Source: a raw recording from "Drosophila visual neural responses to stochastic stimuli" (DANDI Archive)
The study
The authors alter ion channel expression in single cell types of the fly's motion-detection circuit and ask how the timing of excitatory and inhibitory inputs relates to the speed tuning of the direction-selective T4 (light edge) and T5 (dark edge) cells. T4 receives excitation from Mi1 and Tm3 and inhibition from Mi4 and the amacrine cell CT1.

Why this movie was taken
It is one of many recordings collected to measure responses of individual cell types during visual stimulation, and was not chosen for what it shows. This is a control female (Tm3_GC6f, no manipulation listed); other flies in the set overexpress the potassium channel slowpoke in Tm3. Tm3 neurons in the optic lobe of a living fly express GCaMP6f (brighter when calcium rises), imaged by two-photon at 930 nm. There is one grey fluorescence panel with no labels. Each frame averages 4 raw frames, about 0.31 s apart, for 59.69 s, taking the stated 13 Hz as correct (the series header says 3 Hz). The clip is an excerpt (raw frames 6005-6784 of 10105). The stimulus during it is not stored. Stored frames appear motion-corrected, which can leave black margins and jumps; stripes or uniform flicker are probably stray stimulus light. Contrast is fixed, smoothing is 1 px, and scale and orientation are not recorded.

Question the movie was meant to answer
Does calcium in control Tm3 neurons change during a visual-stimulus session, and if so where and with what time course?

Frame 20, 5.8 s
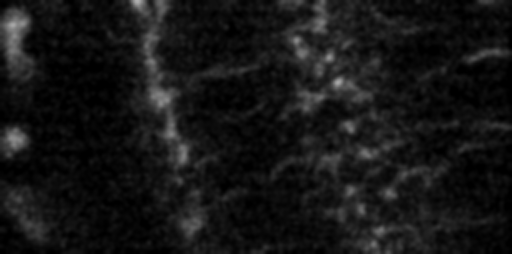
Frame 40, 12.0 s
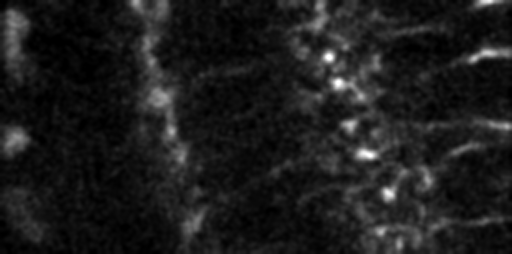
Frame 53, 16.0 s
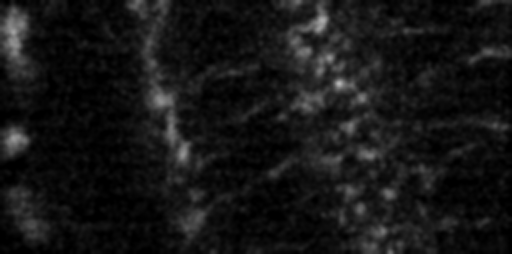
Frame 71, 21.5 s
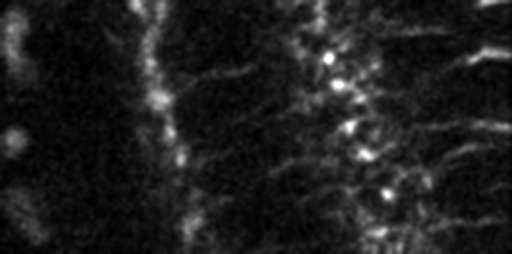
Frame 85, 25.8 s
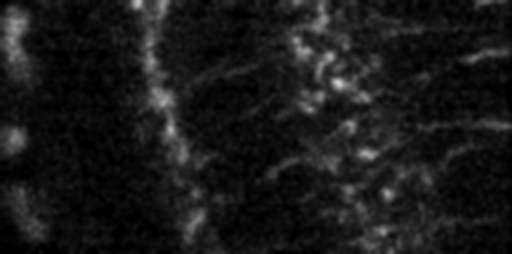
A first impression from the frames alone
The two arbor layers part company in both directions, so neither is a scaled or delayed copy of the other. Seen: at 3.4, 11.7 and 23.7 s the main boutons are bright while the narrow band has sagged. At 5.5 and 25.8 s, by contrast, the boutons lose brightness earlier or more than the band, which is still fairly bright. If the band simply filtered the bouton signal more slowly, it should fall less than the boutons in brief dips, but it falls more at 3.4 s (about half against a quarter) and returns later near 23.4-24.3 s. Inference: the layers receive partly different drive or inhibition, or they belong to partly different sets of cells in this optical section. For a relay whose timing sets the excitation of T4, a distal arbor that is interrupted while the inner arbor keeps its calcium would be a notable form of compartmentalization. Boutons near the display limit may hide part of their dips, but at 11.7 s several are below it.

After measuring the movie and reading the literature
Two arbor layers nearly match, with small differences
In one fly the outer branches of a set of visual neurons dim slightly later than the inner ones at the end of every bright period (11 of 11 in two recordings), but in three other flies the order is mostly reversed (2 of 16), so this is not shown to be a property of the cell type.

What is missing comes first: the stimulus is unknown, no single cell can be followed between layers, axial movement cannot be measured, and the full-rate raw data were not available. The one test of generality that could be run came out against the finding: the band falls late in 6 of 6 epochs here and 5 of 5 in the same fly's sister movie, but in only 2 of 16 in three other control flies.

Tm3 calcium rises and falls on a cycle of about 9.85 s in every compartment. In never-clipped pixels the boutons predict the outer band with cross-validated R2 of 0.94-0.95. A filter, a quadratic or both do not exceed 0.951, whereas interleaved halves of the band agree at 0.998. So the band is nearly, but not exactly, a copy.

The listed moments mostly hold. At 11.7 s the band stands at 0.24 of its range, boutons at 0.46, trunks at 0.68; from 5.2 to 5.5 s the band loses 6% and boutons 17-21%. Others are weaker: the 3.4 s dip is 47% against 36-42%, and at 25.5 s never-clipped boutons are down only 5% while diffuse broad-zone pixels are flat. The early deficit of the band occurs in only 4 of 6 epochs. Inter-layer neurites follow the band and trunks lead the boutons, so the pattern is a gradient rather than two clean compartments.

Is it layer or column? Overall prediction is only slightly better within a layer than between layers (0.960 against 0.920). At the falls, however, all four disjoint quarter pairs show the same residual (+0.26 to +0.31 SD), while quarters of the band differ by at most 0.04. This rules out haphazard column sampling for that part. An ordered offset between the columns seen in each layer, focus movement, or true compartmentalization all remain; Tm3 collaterals are wide and not tied to a column (PMC5435463). The sign reversal survives matching of bouton masks for modulation.

Clipping exaggerates the 3.4 s dip but does not create the mismatch. Averaging applies equally to all layers, so it limits timing (the 0.09 s mean lag is below one frame) without explaining the difference. A one-minute excerpt limits the count.

A larger departure lies inside the broad zone: its distal-edge puncta go opposite to the proximal ones at dips (13 of 14) and falls (14 of 14), and similar clusters appear in the sister movie. They may be another sublayer or cell type.

The nearest paper opened compares C2 and C3 by layer (PMC13211874). The source paper could not be read.

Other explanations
1. Compartmentalized calcium in single Tm3 cells (local drive, inhibition or calcium handling), about 0.22. For: uniform along the layers in this fly; graded from band and inter-layer neurites to boutons to trunks. Against: sign reversed in the three other control flies; no cell followed between layers.
2. Axial (focus) movement or out-of-focus light, about 0.15. For: would differ by layer, be uniform along it, and have a fly-specific sign. Against: in-plane shift is not correlated with the residual; axial movement itself cannot be tested without a second fluorophore.
3. Another sublayer or labelled cell type mixed into the masks, about 0.12. For: distal-edge puncta behave oppositely; in rec_15982281 matching the bouton mask for modulation raised R2 from 0.49 to 0.916. Against: the sign does not change with matching in any of the five control movies.
4. Indicator saturation or buffering, about 0.08. A quadratic adds 0.009 to R2; errors at dips and falls are opposite.
5. Display clipping or frame averaging, about 0.03. Clipping exaggerates the 3.4 s contrast only. All layers are averaged over the same raw frames, so averaging blurs timing but should not by itself create a layer difference.

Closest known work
Nearest opened: PMC13211874. C2 and C3 calcium compared across medulla layers M1, M5, M8, M9; amplitude weaker proximally, kinetics called similar. Same: one medulla cell type compared by layer. Differs: other cell types, amplitude rather than timing, known flashes. Left as new: a layer-ordered timing mismatch in Tm3, in one fly only.
PMC5435463 (opened): Tm3 wide collaterals in M1 and M5, no fixed column; anatomy only.
PMC6823504 (opened): stochastic full-field stimuli with about 13 Hz imaging of Mi1; no layer comparison in the passages read.
PMC8371135 (opened): Tm2/Tm9/CT1 receptive fields; cites CT1 compartmentalization.
From memory only, not opened: Yang et al. 2016 subcellular voltage and calcium imaging in fly visual neurons, likely the closest relative; the ids I tried for it, Matulis 2020 and Behnia 2014 were unavailable.

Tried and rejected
Clipping as full cause: rejected with never-clipped masks. In-plane motion: rejected. Pure delay or one filter, with or without a quadratic: does not reach the ceiling. Haphazard column sampling: my first preference, now rejected for the falls. Mask mismatch as the cause of the sign reversal: not supported by modulation-matched masks. Consistent sign across flies: rejected. A first few-ROI test gave band halves predicting each other at R2 0.85, worse than boutons to band (0.898), and residual correlation of only 0.23 between columns; it crashed early and was replaced by pixel masks, which ordered them the other way. Half-fall values such as 0.89 s and 0.62 s against trunks are crossing outliers and were not used. Not possible here: raw full-rate data, axial motion, single cells, the stimulus.

